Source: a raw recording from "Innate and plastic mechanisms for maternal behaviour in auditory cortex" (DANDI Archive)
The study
Pups away from the nest emit ultrasonic distress calls, and virgin female mice can learn to retrieve them while co-housed with a mother and litter. The authors image calcium in excitatory or inhibitory neurons of the auditory cortex of female mice during pure tones, pup calls and calls morphed in tempo, and ask how much of the sensitivity to calls is innate and how experience and oxytocin shape it.

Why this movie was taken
It is one of many recordings, made at stages such as naive baseline, first retrieval, 24 hours later and 6 days later. This C57BL/6 virgin female was co-housed and imaged 24 h after first retrieving pups. In vivo two-photon imaging of excitatory neurons; the indicator is not named. Grey brightness is calcium signal: a cell brightens as calcium rises with firing. Pup calls with changed intervals between syllables were played, but sound times are not stored. One panel, 232 frames about 0.26 s apart, 59.14 s, cut from raw frames 187-420 of 820. A 3-frame running mean (0.8 s) and slight smoothing blur fast changes; contrast is fixed. Motion and bleaching are not corrected, so shifts of the whole field can mimic changes. Scale and orientation are unknown. Not chosen for its content; it may be uneventful.

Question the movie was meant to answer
Do excitatory neurons in this field change brightness while tempo-morphed calls are played, and if so which cells, when and how often?

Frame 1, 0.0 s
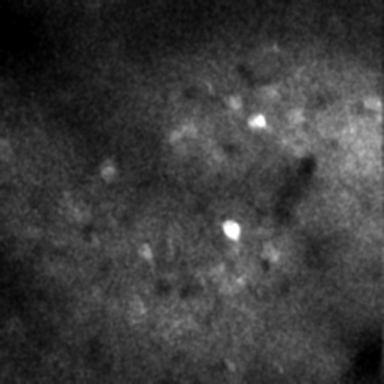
The auditory cortex of an awake or lightly restrained mouse (the state is not given) holds excitatory neurons embedded in neuropil, the felt of dendrites and axons through which they exchange input. When such a neuron fires, voltage-gated channels admit calcium, which the indicator binds; each burst therefore gives a fast rise and a decay usually lasting about a second. In other work, auditory cortical neurons answer calls sparsely and unreliably, and maternal experience with oxytocin can reshape their tuning to call tempo, probably by shifting the balance of excitation and inhibition. This female retrieved pups a day earlier, so the recording asks which of her cells respond when syllable spacing is altered.

At the outset, two compact somata far outshine the rest, while perhaps half a dozen others stand only slightly above the diffuse neuropil glow. The two could be firing, but one frame cannot separate that from heavy indicator expression or a chronically calcium-loaded, unhealthy cell; only a later rise or fall would. Most neurons are probably at low resting calcium, hard to distinguish from neuropil. The dark oblong gap between the bright cells and the brighter neuropil is probably a blood vessel, which lacks indicator and shadows tissue beneath it.

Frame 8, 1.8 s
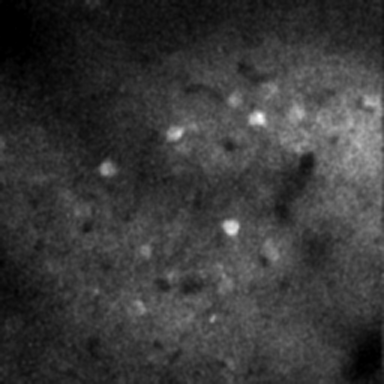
The excitatory neurons are firing one by one rather than as a group. The brightest soma holds its level to about 0.5 s, then dims steadily to 1.8 s, as expected when a burst ends and pumps and exchangers clear calcium. Its centre now looks darker than its rim, suggesting a nucleus that excludes indicator. Both signs argue against the chronically loaded, unhealthy cell I had considered. The other bright soma dims only slightly.

Meanwhile, a neuron in the lower left brightens by 0.3 s and fades over the next second, a brief transient. The isolated cell on the left rises over the first second and stays raised. A fourth, across from the second bright soma, starts near 1.0 s and is still elevated at 1.8 s. The tissue shifts slightly, perhaps in depth too, but these staggered, opposing changes are hard to explain by motion alone. Without sound times, call-evoked and spontaneous firing cannot be separated.

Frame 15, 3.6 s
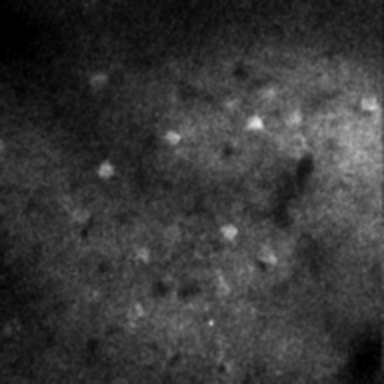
The excitatory neurons mostly hold or clear calcium here, and one more begins to rise. The bright soma beside the vessel's lower end keeps dimming steadily, consistent with calcium being pumped out after firing, while the one above the vessel stays bright and the isolated left cell and the soma across from the bright upper one stay raised. A previously invisible neuron in the dim tissue beyond the isolated cell emerges from about 2.3-2.6 s and is clearest at 3.6 s, probably firing at a modest rate.

The brain also moves. The somata shift together by roughly a quarter of a cell body between 1.8 and 3.6 s, and the small vessels near the upper somata look fainter for part of that time. Once this sideways shift is allowed for, the tissue texture and the steadily lit cells look the same, so any change of depth is small and explains little of the brightening. Neuropil sinks slightly, with no sign of a strong shared response.

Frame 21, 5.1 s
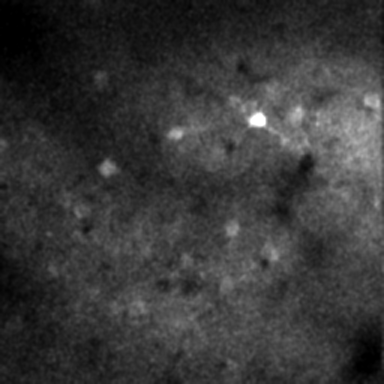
The excitatory neuron above the vessel is probably firing a fresh burst. Its soma brightens from about 4.1 s until the display clips, so the peak cannot be read, and it fills from a small triangle to a rounder body. A process running toward the vessel's upper end, faintly visible from 3.8 s, stands out by 5.1 s. Back-propagating spikes can open calcium channels in dendrites, which would light both compartments together. On its opposite side a small soma wedged against it begins to brighten at 5.1 s, so the burst is no longer quite alone.

The brain jerks sideways by a few micrometres at most near 4.5-5.1 s, about a fifth of a soma, but steadily lit cells and the vessel survive it unchanged, so movement is a poor explanation for one cell's rise. The small punctum and short process in the lower tissue fade within about a second, like brief neurite transients, and the upper left neuron eases. The soma below the vessel keeps dimming. The link to a call remains unknown.

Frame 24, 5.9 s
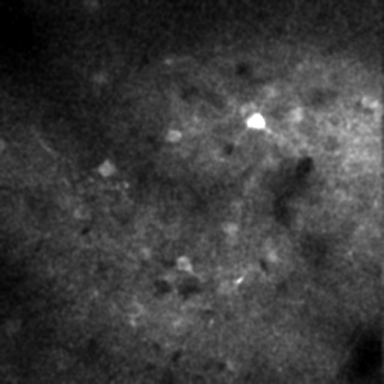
The network is entering a shared episode of activity, in which somata, fine processes and the neuropil between them brighten within about a second. The soma wedged against the neuron above the vessel peaks near 5.4-5.6 s and is already fading by 5.9 s, a brief transient. The short process in the lower tissue lights from about 5.4 s, puncta and a thin neurite appear around the isolated left cell, and a hazy band, probably an active dendrite slightly out of focus, emerges along the vessel and changes its apparent outline.

The neuron beside the paired dark gaps brightens from faint at 5.1 s to a clear ring with a short process by 5.9 s, the ring fitting a nucleus that excludes indicator. Neuropil rises steadily across the field, by several percent, as expected when many axons and dendrites become active together.

A change of depth would have altered the steadily lit cells and small vessels too, and these stay put. The neuron above the vessel still clips, so continued firing and slow decay look alike, and the soma below the vessel dims further.

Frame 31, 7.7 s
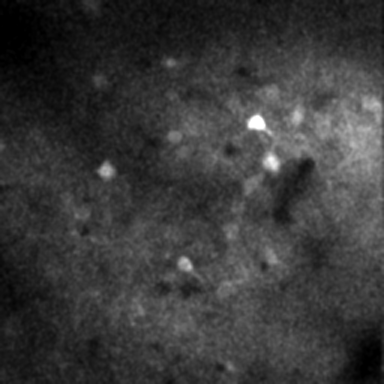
The shared episode peaks and passes, and it includes the neuropil. The felt of axons and dendrites brightens across almost the whole field to a maximum near 6.4 s, about a tenth above its level two seconds earlier, then sinks back by 7.7 s. In other sensory cortex, neuropil signals are far more coherent across the tissue than those of neighbouring cell bodies (PMC5519560), which fits a common input arriving while somata respond selectively.

The neuron beside the paired dark gaps rises in two steps to a peak near 7.2 s and is fading at 7.7 s, its short process still visible: a brief burst followed by calcium clearance. The neuron at the vessel's upper end climbs from about 5.6 s to a bright soma by 7.7 s, together with a band running down beside the vessel that may be its dendrite. The isolated left cell also rises from 6 s. A long process linking the neuron above the vessel to the tissue at its upper left lights near 6.4-6.9 s and fades.

Whether a call, movement or arousal drove this wave cannot be told.

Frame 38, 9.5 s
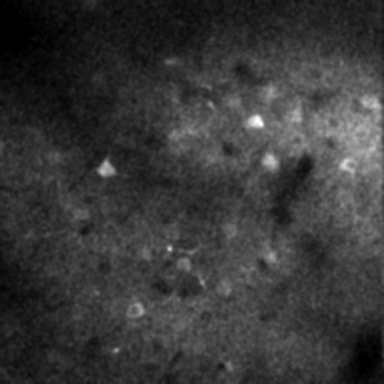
The neuron beside the paired dark gaps is clearing its calcium. It fades clearly by 8.2 s and is only a pale disc by 9.5 s, which completes a brief burst. The neuron at the vessel's upper end also eases, and the one above it drops partly below the display limit.

Other cells rise as these fall. The isolated left cell climbs to its highest level near 8.7 s and shows a triangular outline with a thin process at its apex, a pyramidal-like profile. A ring-shaped soma in the lower tissue, faint but present throughout, brightens from about 8.7 s to 9.5 s, so calcium influx fits better than entry into focus; its dark centre fits an indicator-poor nucleus. A second ring, right of the vessel, appears near 9.0 s, and a punctum with a short process lights beside the paired gaps.

Steadily lit cells and the vessel hold their appearance, so there is no evidence that the plane has moved to another depth. Neuropil is back at its earlier level.

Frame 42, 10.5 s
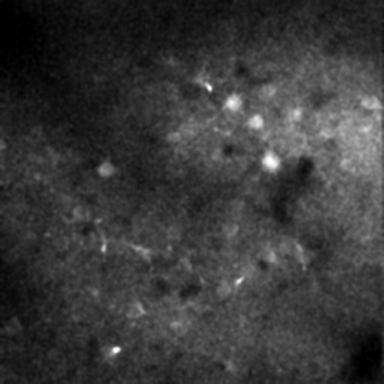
Several neurons and processes switch on together within about a second, the tightest cluster of activity so far. Between 9.5 and 10.5 s the left neighbour of the neuron above the vessel climbs from faint to bright, and the soma at the vessel's upper end, still raised from its earlier burst, brightens again. A short process near that neighbour, a bright compact spot in the lower tissue and several neurites to either side of the paired gaps light at the same time. Calcium entry in cells and in the dendrites of neurons lying out of the plane would explain this.

Other neurons are falling over the same second: the isolated left cell declines from its peak, the ring right of the vessel disappears, the lower ring fades and the neuron above the vessel dims. These look like ordinary calcium clearance. The vessel, small dark gaps and steadily lit cells do not change with them, so a new imaging depth is unlikely.

Neuropil barely rises, so the cluster involves selected cells and branches rather than the whole tissue.

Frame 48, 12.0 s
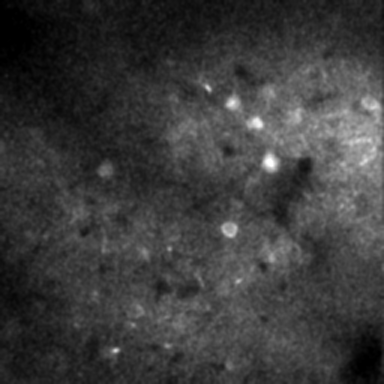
One excitatory neuron, left of the vessel's lower end, has probably begun a burst and gives the clearest onset so far. Its soma sits as a faint disc from 10.5 to 11.8 s, then jumps by 12.0 s to a bright ring around a dimmer centre, consistent with calcium filling the cytoplasm around an indicator-poor nucleus. The cell was already visible in the same place, and neither the vessel edge nor the nearby somata change comparably at that step.

The neuropil starts to rise with it, most strongly in the bright tissue right of the vessel, where fine streaks appear from 11.8 s. Fibres that become active would look like this, so a second wave of shared input is probably beginning as this cell fires.

Meanwhile the left neighbour of the neuron above the vessel and the soma at the vessel's upper end peak near 11 s and begin to ease, the lower neurites fade by 11.3 s, and the isolated left cell dims smoothly, all consistent with clearance. The neuron above the vessel rises slightly near 11 s.

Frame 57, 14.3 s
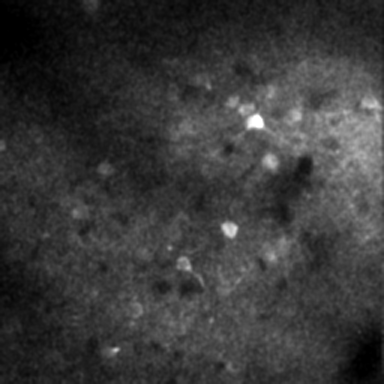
A second shared wave passes through the neuropil, and several neurons burst around it. The felt of processes brightens on both sides of the field to a peak near 12.3-12.5 s, about six percent above its level before, and settles by 14 s. The soma left of the vessel's lower end rises with it, holds to 13.6 s and clearly dims by 14.3 s, which supports a burst sustained by continued spiking. The small soma wedged between the neuron above the vessel and its left neighbour lights again from 12.8 s, peaks near 13.3-13.6 s and fades, and the compact spot in the lower tissue brightens a second time.

The neuron above the vessel dims until 13.6 s, then climbs to clipping by 14.3 s as two processes appear at its base, probably basal dendrites sharing the influx. The neuron beside the paired dark gaps reappears in the same step; its process was visible beforehand, so a second burst fits. These last two rises nearly coincide, but two cells cannot establish shared or call-driven input.

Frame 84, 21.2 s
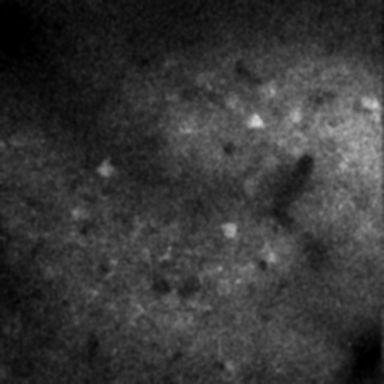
The excitatory neurons continue to fire in staggered episodes. The soma left of the vessel's lower end decays until about 17 s, supporting the earlier burst, then brightens again to a peak near 20.0 s and dims by 21.2 s, a second calcium influx. The neuron above the vessel clips until about 20 s, with basal processes visible, then falls to a plain triangle by 21.2 s; sustained spiking followed by clearance fits.

The neuron beside the paired dark gaps dips at 15.4 s, rebounds to a peak near 16.6 s and then declines smoothly until it is hardly visible by 20-21 s, a third burst and its decay. The soma at the vessel's upper end sinks just as smoothly over many seconds, so its calcium is cleared unusually slowly or refilled by occasional spikes. The isolated left cell jumps between 18.4 and 19.7 s, regains its apical process and fades again, a new burst. A ring-shaped soma at the far left lights at the same time, as neuropil rises briefly by about four percent near 19 s. Call timing remains unknown.

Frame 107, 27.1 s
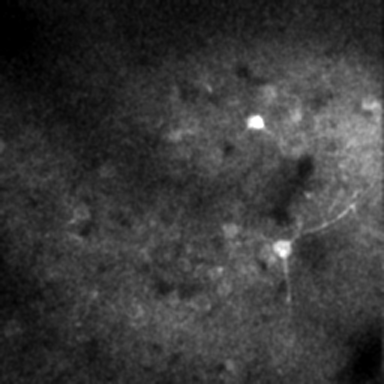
An excitatory neuron just below the vessel's lower end has almost certainly fired a strong burst, the clearest event so far. At 26.1 s no distinct soma stands out there; by 26.9 s a soma and two processes appear together, one long and curving, one straighter, and at 27.1 s the soma is very bright. The vessel, the paired dark gaps and the dimmer soma beside it stay nearly unchanged, so abrupt calcium entry explains this. Back-propagating spikes probably opened calcium channels along its dendrites, which happen to lie in the plane. Its earlier invisibility suggests that other quiet neurons may be hidden in the neuropil.

The neuron above the vessel fades nearly to background by 24.1 s, then brightens abruptly and clips by 25.1 s, probably a new burst after calcium clearance. It leads the lower neuron by about two seconds, so they fire in sequence, without proof of a connection. A small soma above the paired dark gaps brightens near 23.0-23.6 s and fades, a weaker burst. The soma left of the vessel's lower end and the isolated left cell fade, and neuropil changes little.

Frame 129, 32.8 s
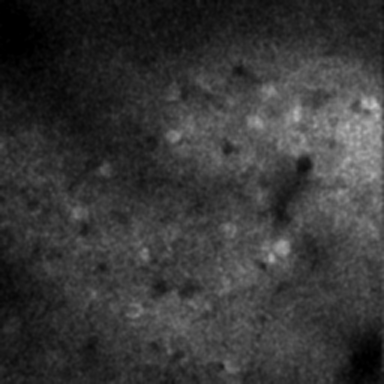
The strong burst below the vessel ends and its calcium is cleared, dendrites first. That neuron's soma clips from about 27.4 to 28.9 s, so its peak cannot be read, then fades to a pale disc by 32.8 s. Its long process is already thinning at 28.9 s, while the soma is still very bright, and is lost by 30.0 s. Thin dendrites, with more membrane per volume, should clear calcium faster, and the dimmer partner soma and the vessel stay constant, so defocus is unlikely to be the cause. The neuron above the vessel decays alongside it, nearly to background.

A third neuron, in the lower left tissue, lights up from 27.9 s with a process reaching toward the paired dark gaps, peaks near 28.4 s and is mostly dim by 30.0 s, a shorter burst. The isolated left cell, in its familiar diamond shape, and more weakly the soma above the paired gaps, brighten at about 28.4 s. These activations fall within two seconds of each other, which could reflect shared drive or coincidence. The soma across from the neuron above the vessel rises from 30 s and stays raised, while the rest of the plane grows quiet by 32.8 s.

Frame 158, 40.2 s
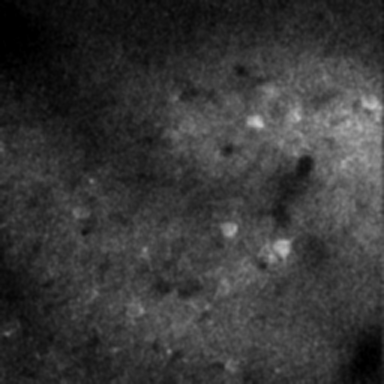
Excitatory neurons return to firing in sequence after the quiet at 32.8 s. The neuron above the vessel begins a new burst at about 34.3 s and is very bright by 34.8 s: two basal processes light up by 35.3 s while the vessel and neighbouring somata hold steady, so calcium influx fits. The processes fade within about a second, but the soma stays bright to 38.9 s and dims by 40.2 s, again suggesting faster clearance in thin dendrites. A ring-shaped soma at the far left lights briefly just before it.

The neuron below the vessel rises modestly from about 34.5 s and surges near 36.6-37.1 s, when its processes reappear, then stays raised. Its surge again follows the upper neuron by about two seconds, as near 25-27 s, though that cell's long earlier burst had no such follower, so a link remains speculative. The neuron beside the paired dark gaps lights up again with its short process from 37.4 s and is fading by 39 s, probably another brief burst. The soma left of the vessel's lower end rises from 39 s and is bright at 40.2 s, probably its third new burst. Neuropil changes little.

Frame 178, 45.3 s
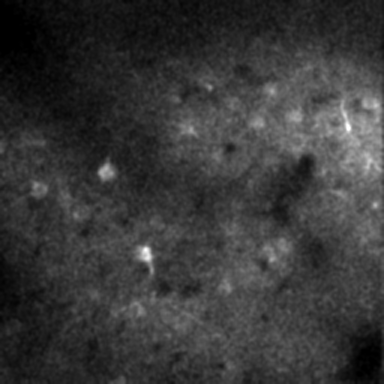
Several excitatory neurons become active almost together by 45.3 s. The neuron above the paired dark gaps, a faint smudge at 44.5 s, now has a very bright soma and a process running toward the gaps. It was faintly visible there before and the vessel barely changes, so a strong burst fits best. A short neurite near the right margin, probably a dendrite, lights up in the same step, and a ring-shaped soma at far left and one in the upper tissue emerge. The isolated left cell joins them: having risen modestly from 41.0 s, it jumps again between 44.3 and 44.8 s. With steadily lit cells unchanged, calcium entry in a subset of neurons explains the group better than refocusing. It could mark shared input, though chance grouping is possible with so many active cells.

Before this, the soma left of the vessel's lower end and the neuron below it fade by about 42.8 s, consistent with calcium clearance. Fine left neurites appear only around 42.0-42.8 s, probably local dendritic or axonal activity.

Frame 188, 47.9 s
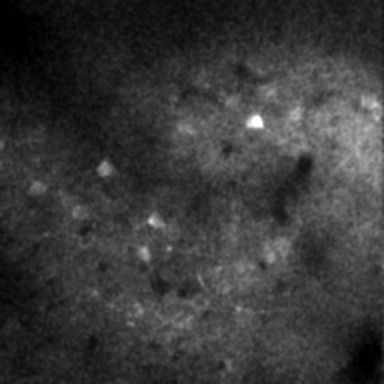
The cluster of activity near 45.3 s gains another excitatory neuron: the triangular cell above the vessel jumps from faint to near clipping by 45.8 s and stays bright to 47.9 s. The vessel and nearby somata barely change at that step, so a new burst of calcium influx fits best, probably sustained by continued spiking. The neuron below the vessel rises only modestly here, so the two-second sequence I speculated about is not repeated.

Meanwhile the neuron above the paired gaps holds to about 46.1 s and then clears calcium, its process thinning with it, which confirms a burst. The right-margin dendrite fades sooner, falling to about half within half a second and disappearing by about 47.4 s, as expected of a thin neurite. The isolated left cell and the far-left ring peak slightly later, near 46.3-47.1 s.

A soma just above the decaying neuron emerges from 46.6 s, together with puncta and neurites nearby, and keeps brightening to 47.9 s. The rest of the plane keeps its focus, so firing is the likelier cause. With such staggered timing, shared call-driven input remains unproven.

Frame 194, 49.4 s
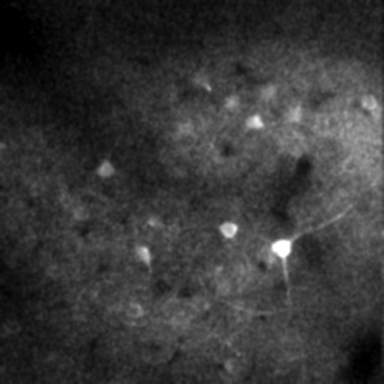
The excitatory neuron below the vessel fires a second strong burst, and several others join within about a second. Its soma, until now a dim member of the adjacent pair, brightens at 48.4 s together with the long curving process and the straighter one seen near 27 s, and it clips by about 48.6-48.9 s. The same branches lighting again, while the vessel and the paired partner stay little changed, fit calcium entry through soma and dendrites, probably driven by back-propagating spikes. By 49.4 s the far end of the long process is already fading while the soma still clips, again suggesting faster clearance in thin dendrites.

The left neighbour of the neuron above the vessel rises from about 48.0 s, and the neuron above the paired gaps brightens again with its process at 48.6-49.2 s, probably a second burst before the first had fully cleared. The soma left of the vessel's lower end follows, a faint ring at 48.9 s that fills by 49.4 s, its fourth new burst. The neuron above the vessel dims, having begun nearly three seconds before the lower neuron, and the far-left ring and isolated cell decay. Neuropil rises only slightly.

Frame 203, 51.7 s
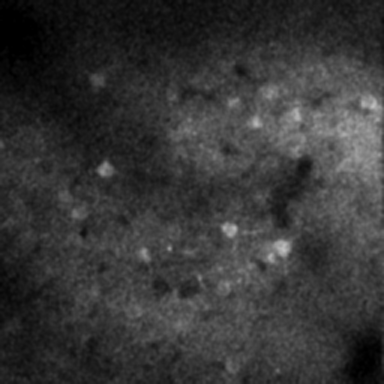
The excitatory neurons are clearing calcium after their late bursts, with one or two smaller new rises. The neuron below the vessel clips until about 49.9 s, then falls steadily to a pale disc by 51.7 s. Its long process shrinks to a stub by 50.2 s with the soma still very bright, which again fits faster clearance in thin dendrites. The neuron above the vessel also dims gradually.

The soma left of the vessel's lower end dims by 50.2 s, then recovers slightly at 50.7 s as two thin processes appear, one pointing toward the vessel. Soma and processes gain together, so a few more spikes reaching its dendrites would explain it, although a small movement near 49.7 s leaves some room for focus. An upper left soma, in the dim tissue beyond the isolated cell, brightens from about 50.4 s to a peak near 51.2 s and eases, where it had also been bright in the first seconds: probably firing. The isolated left cell recovers a little too. The steadily lit cells and the vessel do not suggest a new depth. Neuropil stays near its earlier level.

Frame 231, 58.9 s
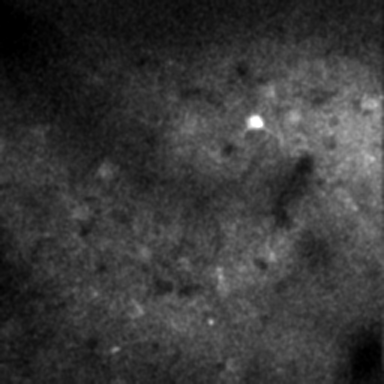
The excitatory neuron above the vessel ends the recording in another burst, in two stages. Its soma sinks to near background by 53.0-54.3 s as calcium is cleared, is very bright by 55.3 s, dips slightly near 56.3 s, then climbs again from about 57.6 s and clips at 58.9 s. Two basal processes are clear by 57.6 s, one reaching toward the vessel's upper end, as this second rise begins. The vessel holds nearly steady, so renewed calcium influx into soma and dendrites fits best.

The neuron below the vessel and the soma left of the vessel's lower end fall gradually into the neuropil by about 57 s, consistent with clearance. Others stay active. A soma at the lower field edge lights abruptly at 52.7-53.2 s, fades and lights again near 55.5 s, so it fires at least twice, and a second edge soma brightens more slowly to about 55 s. The neuron above the paired gaps rises again at 54.5-55 s, just before the neuron above the vessel. A short neurite and a punctum beside the paired gaps light near 57.3 s, probably local activity.

Neuropil rises by only a few percent near 55.4 s. Without sound times, call sensitivity cannot be read from this interval.

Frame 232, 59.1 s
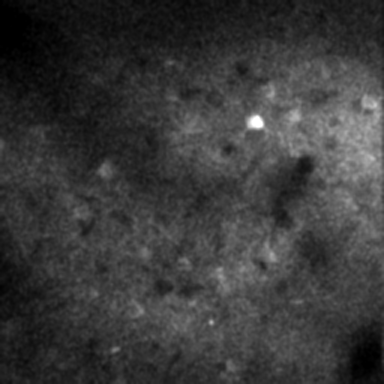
The excitatory neuron above the vessel is still loaded with calcium as the recording ends, so its last burst outlasts the movie and its decay is never seen. Its soma still clips, while its two basal processes fade within a single frame, the one toward the vessel's upper end breaking into faint fragments. Faster clearance in thin dendrites could contribute, and so could a small movement, because the vessel's outline changes slightly in the same step. I therefore cannot tell whether spiking has stopped.

The isolated left cell becomes slightly more distinct, and the neuropil brightens by two or three percent across the centre, lower and left tissue, continuing a rise over the last half second. This resembles the start of the earlier shared waves, but the movie stops before it can grow or fail. No other neuron shows a convincing new burst.

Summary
Excitatory neurons in this auditory cortex patch admit calcium when they spike, then clear it over about two seconds in most cells measured. Somatic bursts were mostly staggered, but the neuropil brightened together at least twice, by about 10% near 6.4 s and 6% near 12.4 s.

The neuron above the vessel was the most regular, with burst onsets near 4.1, 13.8, 25, 34.4, 45.6 and 54.8 s; its last burst outlasts the movie. The soma left of the vessel's lower end was bright at the start, then brightened near 12, 19-20, 39 and 49 s. The neuron below the vessel fired strongly near 27 and 48.5 s, with dendrites lit, and more weakly near 36.6 s. The neuron beside the paired gaps probably fired near 6-7, 14, 16.6 and 37.4 s, the one above them near 23, 28.4, 45.1, 48.8 and 54.8 s, and the isolated left cell near 6, 19, 28.5 and 44.5 s. Onsets were densest around 10 s and 45 s, though not clearly beyond chance.

Sideways movement was small, and the fixed tissue pattern showed no large change of depth, so most of these changes are probably calcium.

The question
Partly answered. Many excitatory neurons changed brightness; the best single onsets are at 12.0, 26.9, 45.1, 45.6 and 48.4 s, where the vessel and neighbours stayed steady. A timed drive is well supported for one cell. The neuron above the vessel burst six times, on average every 10.1 s. In two other recordings from this mouse, one with tempo-morphed and one with prototypical calls, the same neuron burst about every 10.2 s. Counted from the start of each recording, all 18 bursts began within the same two seconds or so of a 10.24 s cycle. A free-running rhythm would not realign, so the cell probably follows the sound schedule, or some other cue tied to it. The neuron beside the paired gaps tends to share this timing, but not securely; no other cell tested did after allowing for the number of cells. Because this neuron also fires with prototypical calls, tempo sensitivity is not shown. Sound times are missing and clipping hides peaks. One day also cannot show an effect of learning.

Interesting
1. One neuron bursts on nearly every cycle while most of those tested do not follow it. In mice trained on complex sounds, about 5% of layer 2/3 auditory cortical cells burst reliably to the learned sound (PMC7459331), and this cell could be similar. I am confident of the timing, not of the sound or of learning. Aligning the full recordings with the sound log, and imaging the cell before first retrieval, would test it.

2. In this movie its onsets alternate between earlier and later by about a second (intervals near 9.3 and 11.2 s), unlike the two other recordings. Different tempos or call exemplars could shift its latency, but six bursts are few. The stimulus order would decide.

3. The neuropil waves near 6 and 12 s do not follow that 10 s cycle, so they are probably not simple responses to every sound. Arousal or movement is possible, though measured sideways motion did not predict neuropil reliably. Pupil and running records would test it.

4. Dendrites of the neuron below the vessel faded before its soma near 28-30 and 49-50 s, and a neurite near the right margin halved within half a second at 45.6 s without a visible soma. Thin processes probably clear calcium faster; the neurite may belong to an out-of-plane cell or carry a local spike. Fast volume imaging of soma and dendrite would decide.

